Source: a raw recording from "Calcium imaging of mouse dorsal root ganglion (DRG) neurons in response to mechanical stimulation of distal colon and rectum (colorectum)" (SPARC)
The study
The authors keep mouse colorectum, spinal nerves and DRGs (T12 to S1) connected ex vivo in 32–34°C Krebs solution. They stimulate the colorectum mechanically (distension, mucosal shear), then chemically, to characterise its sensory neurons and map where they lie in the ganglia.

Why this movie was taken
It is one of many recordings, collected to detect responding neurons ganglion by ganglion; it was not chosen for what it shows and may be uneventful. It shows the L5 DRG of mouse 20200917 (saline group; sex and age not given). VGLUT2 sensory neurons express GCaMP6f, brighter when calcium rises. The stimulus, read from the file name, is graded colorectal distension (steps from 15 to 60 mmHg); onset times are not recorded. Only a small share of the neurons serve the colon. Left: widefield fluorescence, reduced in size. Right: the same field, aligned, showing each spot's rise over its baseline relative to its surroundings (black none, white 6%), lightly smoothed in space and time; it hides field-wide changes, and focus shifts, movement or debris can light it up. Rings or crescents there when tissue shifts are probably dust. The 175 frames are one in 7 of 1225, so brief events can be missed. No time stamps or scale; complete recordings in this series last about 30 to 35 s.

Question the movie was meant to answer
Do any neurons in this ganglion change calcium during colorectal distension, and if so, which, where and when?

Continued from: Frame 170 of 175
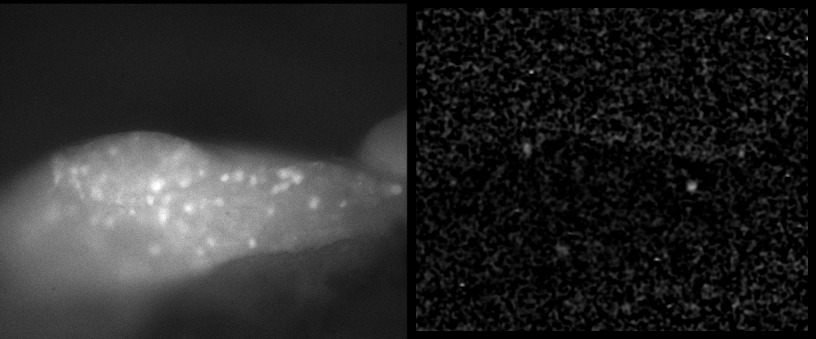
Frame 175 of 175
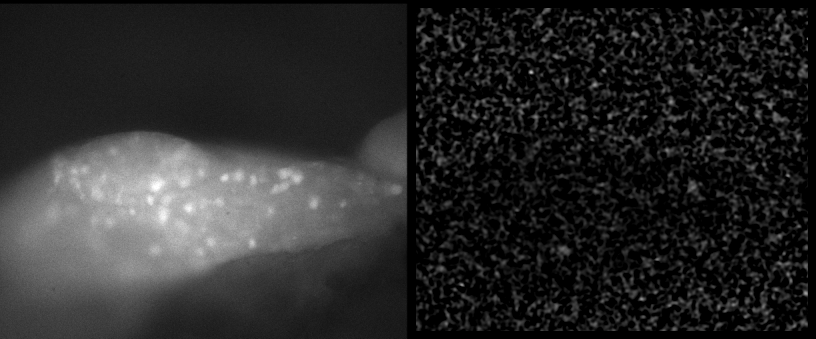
The domed-part neuron is returning to rest: its remaining glow sinks close to the flicker within about 0.4 s and no further burst follows, as expected when spiking stops and pumps finish clearing calcium.

The cluster-edge soma instead holds its glow, about 2% above its baseline, even as the strip along the ganglion's upper margin and the dark zone beside the cell soften. This argues against a brief tissue shift as its cause. However, the glow is the end of a slow climb that began in the first half of the recording, and no separate spike-like rises were seen in it. The cell itself has scarcely brightened; its surroundings have bleached by nearly 5%. It may be a slow calcium load, a cell that bleaches less, or focus drift, and sustained firing is not shown. Its small dip in the final frame is not calcium clearance, because flicker rises across the whole field there, probably as smoothing has fewer frames at the recording's end. The lower soma stays faint.

Overall, one neuron fired convincingly late in the recording, another changed slowly for an unknown reason, and most L5 neurons stayed silent. Without pressure timing, neither can be called colonic.

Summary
Sensory neurons in this L5 ganglion send one axon branch to the periphery and one to the spinal cord. When spikes invade a soma, calcium channels open and GCaMP6f brightens, then dims as pumps clear the calcium. Times below assume a recording of about 33 s.

For the first 20 s (frames 1–105) no neuron gave a clear transient. The brightest central soma gave three unconfirmed glows of about 1%, and weak signals along the upper margin came and went, probably from small tissue shifts. A soma at the edge of the bright cluster toward the narrow end crept up relative to its bleaching surroundings through most of the recording. At about 20 s (frame 106) the preparation jumped, and a dim lower soma brightened with it. At about 28–29 s (frames 150–155) a neuron in the domed part, barely visible at rest beside a dim labelled soma, rose in two steps to about 9%, then partly fell. It peaked again at about 31 s (frame 163), perhaps gave a small third rise (frame 168), and faded by the end (frame 175).

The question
The movie answers this partly. One neuron, in the domed part, very probably changed calcium: frames 150–159 show its first rise and partial fall, and frames 160–171 its second peak and decay. The cluster-edge soma differs from nearly all others in its slow climb, distinguishable from about frame 80, but it shows no separate transients and its own brightness hardly changed, so firing is not shown. The lower soma (from frame 106) is best explained by movement, and no other soma showed a convincing change. Whether distension caused the domed-part activity cannot be told, because onset times are missing. In a similar preparation only 7 of 791 colorectal afferents lay in L5, all high-threshold (PMC6513768). Late activity in one cell would fit that, but equally spontaneous firing. Single spikes in deep or blurred cells and brief events could have been missed.

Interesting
The domed-part neuron fired in two bursts without fully returning to baseline between them. This could reflect pressure steps, gut contractions or intrinsic bursting. I am fairly sure of the two peaks, less of the small third rise, and unsure of the cause. Recording pressure and gut movement alongside full-rate imaging, with repeated and sham distensions, would separate these.

The preparation seems to move on a schedule. Small shifts near the start and at frames 36, 70 and 106, roughly 6 to 7 s apart, recur at nearly the same frames in a second recording of this ganglion at another focal level. Pressure steps tugging on the nerves would explain this, a guess held with moderate confidence. If so, tissue movement could serve as a stimulus marker. The domed-part neuron fired about 8 s after the last clear shift, so it is not tied to any one of them. A synchronised pressure trace would test this.

The cluster-edge soma's slow climb could be calcium loading, slower bleaching or focus drift. A calcium-insensitive reference dye, an unstimulated recording and nerve block with lidocaine or tetrodotoxin would separate these.

The convincing responder was nearly invisible at rest, while most bright somata stayed silent. Bright cells may simply express more indicator, serve other targets or be calcium-loaded and unhealthy. One responder is too few to show a link. Electrical stimulation of the spinal nerve or high potassium would show which bright cells can still respond, and retrograde tracing from the colon would show which serve it.

